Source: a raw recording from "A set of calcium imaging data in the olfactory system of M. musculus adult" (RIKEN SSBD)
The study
Two-photon GCaMP calcium imaging in living adult mice, at several levels of the olfactory system, comparing activity during nasal airflow (natural breathing, artificial sniffing or continuous flow) and during odors at several dilutions.

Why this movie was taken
It is one trial of a series pairing guaiacol or acetophenone with periodic or continuous airflow. From its file label, this one is acetophenone 1:100 with continuous nasal airflow instead of sniff pulses; the odor itself may be pulsed. The signal is inferred to come from mitral/tufted cells (dendrites in glomeruli), but no structure is labelled. The GCaMP variant is not recorded. Both panels show the same 509 x 24 µm strip. Top: fluorescence in gray. Bottom: dF/F against the mean of 47-52 s, blurred by 4 µm; black no change, red +30%, yellow +80%, white +150% or more, blue -25%, cyan -50%. Frames are 0.106 s apart, each the mean of 3 scans, covering 47.0 to 68.8 s of a 76 s recording. Stimulus times are not recorded; an onset near 54 s is only inferred from sampled trials of the series. Motion and bleaching are not corrected. The recording was not chosen for what it shows.

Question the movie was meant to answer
Does fluorescence in this strip change around the presumed odor time under continuous airflow, and if so where, when and in which direction?

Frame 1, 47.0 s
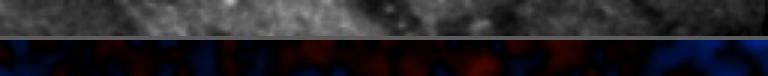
The tissue is probably the glomerular layer of a living mouse olfactory bulb, where mitral and tufted cells spread dendritic tufts to collect input from olfactory sensory neurons. In other work, sensory neurons expressing one receptor type converge on the same glomeruli, so an odor excites some glomeruli and leaves others silent or suppressed through periglomerular and other inhibitory interneurons. Airflow itself can also drive sensory neurons, about half of all glomeruli in imaging work reviewed in [PMC13116878], so sniffing alone can impose a rhythm on the bulb. Continuous flow removes the sniff pulses, letting the trial ask what acetophenone does without them. GCaMP reports calcium entering as these cells depolarise and spike, a delayed and smoothed readout of firing.

The network now appears to be at rest, before the presumed odor. GCaMP is uneven: a broad bright stretch of probable dendritic neuropil is flanked on one side by a dimmer end and on the other by darker gaps, which could be vessels or poorly labelled tissue, leading to the dimmest tissue at the far end. Change from baseline is weak and patchy, with no glomerulus-sized territory clearly active. The far end sits slightly below its 47–52 s mean, perhaps because its cells are less active now than later in that window, but so few photons come from it that noise or a slight tissue shift could do the same.

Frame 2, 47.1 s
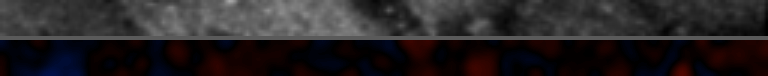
The network still looks at rest, and no glomerulus-sized territory has switched on or off. The far end, below its mean a frame ago, is back near baseline with faint patches of excess, while a small patch in the dim end has dipped instead. Mitral and tufted cells could raise calcium within a tenth of a second, but a GCaMP signal would usually outlast a single frame, so weak patches that reshuffle every frame are more likely photon noise than cells firing and falling silent.

The earlier suggestion that cells at the far end were less active now looks weak, because the deficit vanished within one frame. This flicker sets the floor for the trial: an acetophenone response should hold its place for several frames and fill a coherent patch of neuropil.

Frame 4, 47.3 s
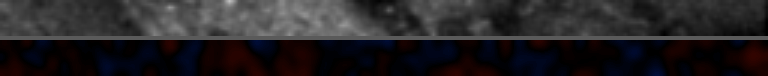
Mitral and tufted cells still show no response that stands out from the resting flicker. A weak GCaMP rise at the far end strengthens and then largely fades within about 0.2 s, and the dip in the dim end also breaks up. Both are too brief, weak and patchy to suggest that a glomerulus was recruited or suppressed, so photon noise is likelier than a burst of firing.

Part of the bright neuropil stays faintly above its 47–52 s mean throughout, though its outline shifts. Low ongoing activity there is possible: in other work, bulb neurons fire spontaneously without odor, in anesthetised rats even when the olfactory nerve is blocked [PMC3166066], and steady airflow could add some mechanosensory drive. Yet the excess averages only 1–2%, and slow bleaching or drift could also lift these early frames above the mean. Only if it outlasts this flicker would it count as tonic activity.

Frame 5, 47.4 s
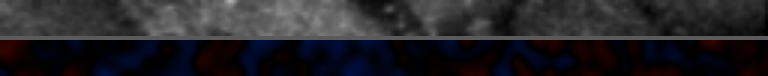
Mitral and tufted cells still appear to be at rest, and the possible tonic activity in the bright neuropil now looks less likely. Only part of that neuropil stays faintly above its mean, while the stretch running toward the dark gap has slipped slightly below it, a change no larger than the flicker elsewhere.

Inhibition from periglomerular cells could lower mitral and tufted firing, but a patchy dip of this size does not show that. The tissue holds its position to within about a tenth of a micrometre, so photon noise is the likelier cause. The faint excess at the far end has also mostly gone. The remaining patch in the bright neuropil is the only candidate for ongoing activity, and a weak one.

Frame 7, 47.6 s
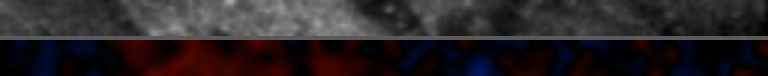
The mitral and tufted dendrites in the bright neuropil may now be firing together, the first change to meet part of the test set earlier. GCaMP rises across almost the whole stretch, from its border with the dim end to the dark gap, within about 0.1 s. The rise averages only about 5%, but it is coherent and respects the tissue boundaries, while the rest of the strip only flickers. That argues against photon noise or a change in laser power. A narrow unresponsive break might separate two glomeruli, though no outline confirms it.

This precedes the presumed odor, so the drive would probably be spontaneous firing, residual breathing or airflow. The tissue does not shift sideways as the neuropil brightens, but a change of focus could still brighten this region, so the rise must persist or recur to count as calcium. If such swings recur during the baseline, they raise its mean, and the weak deficit at 47.4 s, which I ascribed to noise, could simply be a quiet interval.

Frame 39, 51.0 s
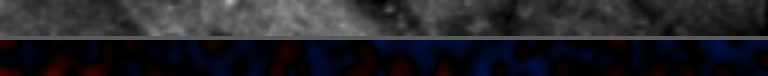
Mitral and tufted cells show no lasting change over these 3.4 s, and the network still looks at rest before the presumed odor. The bright neuropil nevertheless keeps swinging weakly as a unit: the rise at 47.6 s lasts about 0.2 s and gives way to a deficit of about 6% by 48.0 s, a rise of about 5% follows near 49.0–49.1 s, and a weaker excess at 50.7 s becomes a deficit by 50.8 s. It now sits close to its mean, and the dim end keeps only weak patches of excess.

The swings are larger and slower here than in the other neuropil, although the brighter signal should make it the least noisy, so photon noise alone does not explain them. Weak spontaneous activity shared by the dendrites of this region remains plausible. Because the tissue stays within about 0.1–0.2 µm sideways, movement would have to be through focus, which the movie cannot exclude. The slight overall deficit is within the flicker and does not show inhibition. An acetophenone response must exceed these swings and persist.

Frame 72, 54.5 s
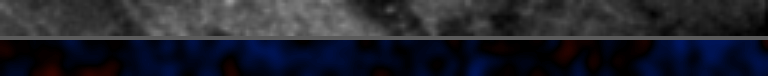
Mitral and tufted cells show no clear acetophenone response by 54.5 s, although the presumed onset near 54 s has passed. The bright neuropil continues its weak resting swings. The largest, at 52.7–53.0 s, lifts the part nearest the dim end by about 10% and reaches the part nearest the dark gap, more weakly, about 0.1 s later. A second, of about 6%, holds in the part nearest the dim end from 53.9 to 54.3 s, reaches the adjoining dimmer tissue last, then drops below the mean. The first precedes the presumed odor and the second is smaller, so neither needs odor to explain it. My 47.1 s test, a coherent patch lasting several frames, was therefore too lenient: a response must also exceed these swings.

Their cause stays open. The two parts of the neuropil swing partly independently, as local spontaneous activity could, and the tissue does not shift sideways with them, though slight focus changes remain possible.

Most of the bright neuropil and the far end now sit about 3–5% below baseline. Odor-driven inhibition is possible, but a deficit this weak fits the same swings, bleaching or drift equally well. Odor may also not yet have reached the epithelium, since its timing is unrecorded.

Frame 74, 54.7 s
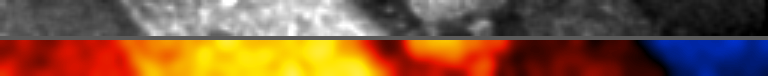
Mitral and tufted dendrites have now probably begun responding to acetophenone, about 0.6 s after the presumed onset. GCaMP in the bright neuropil rises roughly 25% by 54.6 s and about 75% by 54.7 s, far beyond the resting swings, while its texture and borders stay in place, which argues against movement. The whole stretch brightens without the break I saw at 47.6 s. It could be one glomerulus, but at roughly 150 µm across it is wide for one (median effective diameter 78 µm, [PMC12686850]), so two with similar timing are also possible. Neuropil across the dark gap, still near or just below baseline at 54.6 s, then jumps by about 60%, and the dim end rises by about a quarter. The staggered start could reflect receptors of different sensitivity; scattered light from the bright region could add to the weaker rises.

At 54.6 s, when only the bright neuropil has started, the next territory dips by about 7% before it rises, and the far end drops by about 10%, deepening to about 14% behind a sharp border. This favours rapid lateral inhibition through interneurons over the bleaching I suggested at 54.5 s. The strip as a whole has hardly brightened when the dips begin, so detector undershoot is a poor explanation, and the unsubtracted detector offset probably makes the far end's fall look smaller than it is. Without sniff pulses, odor delivery remains the likeliest trigger, but its timing is unrecorded.

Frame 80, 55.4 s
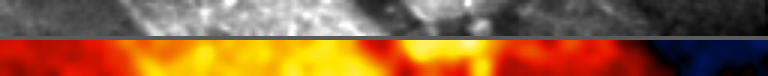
Mitral and tufted dendrites now fire in bursts with different timing between territories. The bright neuropil peaks near 100% at 54.8 s, falls to about 15% by 55.2 s, then returns to over 70% by 55.4 s. Neuropil across the dark gap exceeds 150% and stays there until about 55.2 s, while the next territory jumps from about 10% to 75% within 0.1 s, peaks above 110% at 55.1 s and then fades. These separate time courses, with texture in place, suggest distinct glomeruli with different receptors and local inhibition. The dim end peaks near 57% and stays raised while the bright neuropil is nearly off, which weakens my scattered-light explanation.

The second rise, about 0.6 s after the first, could reflect odor pulses, residual breathing or circuit rhythm. The far end recovers as the bright neuropil quiets and dips slightly when it returns, consistent with phasic inhibition. It recovers while the rest of the strip is still about 50% above baseline, so detector undershoot, which would follow total brightness, fits poorly.

The bright neuropil's calcium signal can fall most of the way within about 0.2–0.3 s, so the quick fall of the weak resting swings is not by itself evidence against firing.

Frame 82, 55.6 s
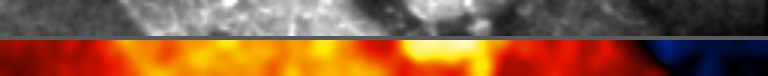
Mitral and tufted dendrites in the bright neuropil complete a second burst, while those across the dark gap are gaining calcium again. GCaMP in the bright neuropil reaches about 90% almost uniformly at 55.5 s, then falls to about 60% by 55.6 s. Across the gap it sinks to about 80% at that peak, then climbs to about 115–120%. The first burst showed the same order, so this lag is probably a property of the two putative glomeruli, set by receptor sensitivity, airflow timing or inhibition, rather than chance.

The next territory drops from about 30% to 13% at the bright neuropil's peak, then recovers. This dip is more than ten times its resting flicker, so it is real; lateral inhibition could produce that alternation, as could excitation arriving at another phase. The dim end has settled to roughly 20%, so its drive is probably weaker than at the start.

The far end reaches its low for this cycle, about 6% below baseline, at the bright neuropil's peak and begins to lift as that neuropil falls. The swing is small, but its phase agrees with the coupling I proposed at 55.4 s.

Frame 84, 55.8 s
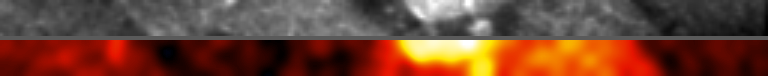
Mitral and tufted dendrites in the bright neuropil end their second burst while those across the dark gap stay strongly active. GCaMP in the bright neuropil falls from about 60% to 25% and then nearly to baseline within 0.2 s, as quickly as after the first burst. A repeated abrupt shut-off suggests that sensory drive stops or inhibition cuts it short. Across the gap, calcium climbs to near 140% at 55.7 s and is still about 130% at 55.8 s, so that putative glomerulus again outlasts its neighbour.

As the bright neuropil quiets, the next territory rises from about 25% to 50%, and the far end crosses from deficit to an excess of nearly 10%. Both move against the bright neuropil and with the territory across the gap, which argues against that territory being the far end's main suppressor. Release from lateral inhibition could explain both rises, as could later-arriving excitation. A detector baseline shift is unlikely, because the dim end barely changes while the far end rises.

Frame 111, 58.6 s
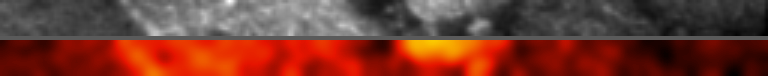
Mitral and tufted dendrites in the bright neuropil still fire in nearly full-sized bursts several cycles into the response, but their neighbours' calcium is lower. GCaMP in the bright neuropil climbs from near 10% at 58.2 s to about 85% at 58.4 s and falls to about 30% by 58.6 s, roughly 0.6 s after a similar phase at 58.0 s. Across the dark gap, its high is now about 80%, down from over 140%, and the next territory's has dropped from about 50% to 26–28%. Receptor adaptation or growing inhibition could explain this selective loss.

The territories now alternate: calcium across the gap drops to about 20% at the bright neuropil's peak, and the next territory falls about 5% below baseline, before both recover. The lag I described at 55.6 s is thus better read as near-antiphase activity, half a cycle or about 0.3 s. Even the far end has joined this second group, pulsing up to about 20% when the bright neuropil is quiet and returning to baseline at its peak, so it is no longer simply suppressed. Lateral inhibition would produce the alternation, as would sensory drive arriving at different phases. Movement is unlikely, because texture stays in place and resting swings were far smaller.

The bursts keep a spacing of 0.60 s to within about a hundredth of a second, the cycle used for artificial sniffs in sister trials. Pulsed odor is therefore the likeliest pacemaker, ahead of breathing or a circuit rhythm, though no valve record confirms it.

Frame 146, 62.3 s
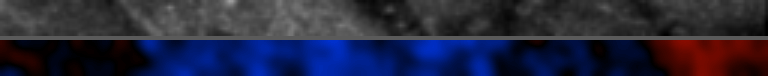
Mitral and tufted dendrites have stopped bursting, and those that responded most strongly have dropped below their resting calcium. The 0.6 s bursts continue to a last peak near 60.2 s in the bright neuropil and 60.6 s across the dark gap. GCaMP in the bright neuropil then plunges to about 30% below baseline at 61.0–61.2 s and has already climbed back to about 12% below by 62.3 s. Across the gap the trough comes later and is shallower, about 20% below from 61.7 s. Acetophenone has probably ended, though adaptation could also silence the cells. Airflow or breathing alone is therefore unlikely to have made the rhythm I described at 58.6 s; it would need odor to act on.

The deficit follows the responders, while the dim end merely fades to baseline by about 62 s and texture holds its place, so uniform bleaching or movement fits poorly. The bright neuropil's recovery within about a second also rules out activity-dependent bleaching as its main cause. It probably reflects suppressed spontaneous firing, through lingering interneuron inhibition, afterhyperpolarisation or less sensory drive.

The far end instead stays about 10–20% above baseline, without the pulses it showed during odor. Release from inhibition by the now quiet glomeruli would explain this, as would delayed excitation, since the excess had already built up during the bursts. It ends at a sharp tissue border, which argues against a detector offset.

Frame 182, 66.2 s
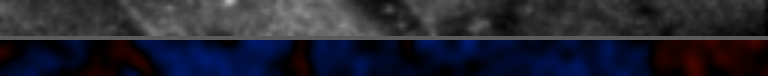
Mitral and tufted dendrites remain out of the bursting state and are recovering from their post-response trough. GCaMP climbs from about 12% to 5% below baseline in the bright neuropil and from about 18% to 6% below across the dark gap. The recovery is uneven: the bright neuropil briefly regains baseline near 65.1 s, dips to about 13% below at 65.4 s and returns, much like the weak swings before odor. This recovery over about 4 s fits waning inhibition or returning spontaneous drive. The next territory now shares a residual deficit of about 5%, so ordinary bleaching may contribute.

The far end's excess has shrunk from about 12% to a few percent and flickers close to baseline. It fades along with the neighbours' deficit, as release from inhibition would predict, but its low signal keeps this tentative.

A small bright body across the gap, which had dipped with its neighbours, rises to nearly 10% above baseline from about 64.5 to 65.8 s, then fades over about 0.4 s. It could be a single juxtaglomerular cell or dendrite firing briefly. However, a thin persistent excess along the dim-end border fits the sideways drift of about 0.2 µm since the baseline, so movement could also explain it.

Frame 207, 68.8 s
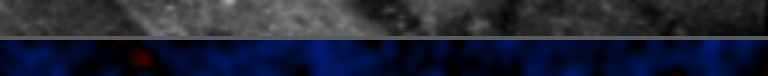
Mitral and tufted dendrites appear to have settled into a quiet state, with no return of bursting. GCaMP in the bright neuropil wavers between about 3% and 10% below baseline, so the recovery I described at 66.2 s has stalled. The dim end and far end now share a similar, flickering deficit of about 5%. Because responders and non-responders are now alike, bleaching or slow focus drift probably explains most of what remains, while the deeper trough at 62.3 s, confined to responders, still fits suppressed firing.

The far end has lost its steady excess, apart from one brief rise of about 8% near 67.5 s that is only slightly larger than its resting flicker. This fits release from inhibition ending as its neighbours recovered. The small excess at the dim-end border sits on a brightness edge, so slight displacement is likelier than local firing.

Overall, the trial shows strong, territory-specific bursts beginning near 54.6 s, then a trough. Continuous airflow therefore did not prevent rhythmic activity. Nothing like it ran before or after the response, and its 0.60 s spacing points to pulsed odor delivery, which remains unrecorded.

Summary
In the olfactory bulb, mitral and tufted dendrites collect sensory input in glomeruli, while interneurons shape when and how long they fire. GCaMP reports their calcium as a smoothed readout of firing. From 47.0 to about 54.5 s the network stayed at rest, with weak swings of up to about 10% in the bright neuropil that could be spontaneous activity or slight focus changes. From about 54.6 s, probably driven by acetophenone, the bright neuropil rose to nearly 100% above baseline, territory across the dark gap passed 150%, the next territory passed 110%, and the far end fell by about 14%. Ten bursts followed, 0.60 s apart, until about 60.6 s. The bright neuropil kept bursts of about 65–90%, while those across the gap and in the next territory shrank and ran in antiphase to it, as distinct glomeruli could, though none is labelled. The far end turned from deficit to pulsing excess by about 56 s. At 61.0–61.2 s the bright neuropil sat about 30% below baseline, followed by a 20% trough across the gap, while the far end stayed above. This largely recovered by 66.2 s; the shared deficit of about 5% at 68.8 s probably reflects bleaching or drift.

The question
Yes: fluorescence changes strongly. It rises from about 54.6 s, first in the bright neuropil, then across the gap, at the dim end (54.7 s) and in the next territory, while the far end falls. The change pulses until about 60.6 s, then reverses in the strongest responders (deepest at 61.0–62.0 s). The movie answers where, when and in which direction clearly for the rises and for the post-response trough, because both far exceed the resting swings while texture holds its place; a second acetophenone trial with continuous flow repeats both, and the far end's fall. It answers less firmly for the far end, where signal is low and the detector offset is not subtracted. It does not establish cause: stimulus times are unrecorded, and no odor-free trial was compared.

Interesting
1. The cells burst at 1.67 Hz only during the response, with intervals of 0.60 s varying by about 0.01 s. Other continuous-flow trials with acetophenone and with guaiacol show the same spacing and no resting rhythm, whereas trials with artificial sniffs show it at rest as well. Odor delivered in 0.6 s pulses is the likeliest pacemaker; free breathing or a circuit rhythm would hardly keep that interval. I am sure of the rhythm and fairly confident of an external pacemaker. Record odor valves, nasal flow and breathing, then compare steady with pulsed odor.

2. Bright neuropil and territory across the gap alternate, about half a cycle (0.3 s) apart, as the latter's response weakens; the next territory and far end pulse with the latter. This could mean lateral inhibition, or receptors with different latency and adaptation. The offset is certain, the mechanism is not. Image faster, compare sensory-terminal with mitral/tufted calcium, and block GABA receptors locally.

3. The far end and, for one frame, the next territory dip at 54.6 s, when only the bright neuropil has started. This suggests rapid inhibition between glomeruli, and the almost unchanged brightness of the strip at that moment argues against detector undershoot. The far end later exceeds baseline during the bursts as well as the trough, so release from inhibition is not the whole story. Confidence is moderate for the dip and low for the rise. Repeat with a calcium-insensitive reference dye and dark-offset measurements, then silence interneurons.

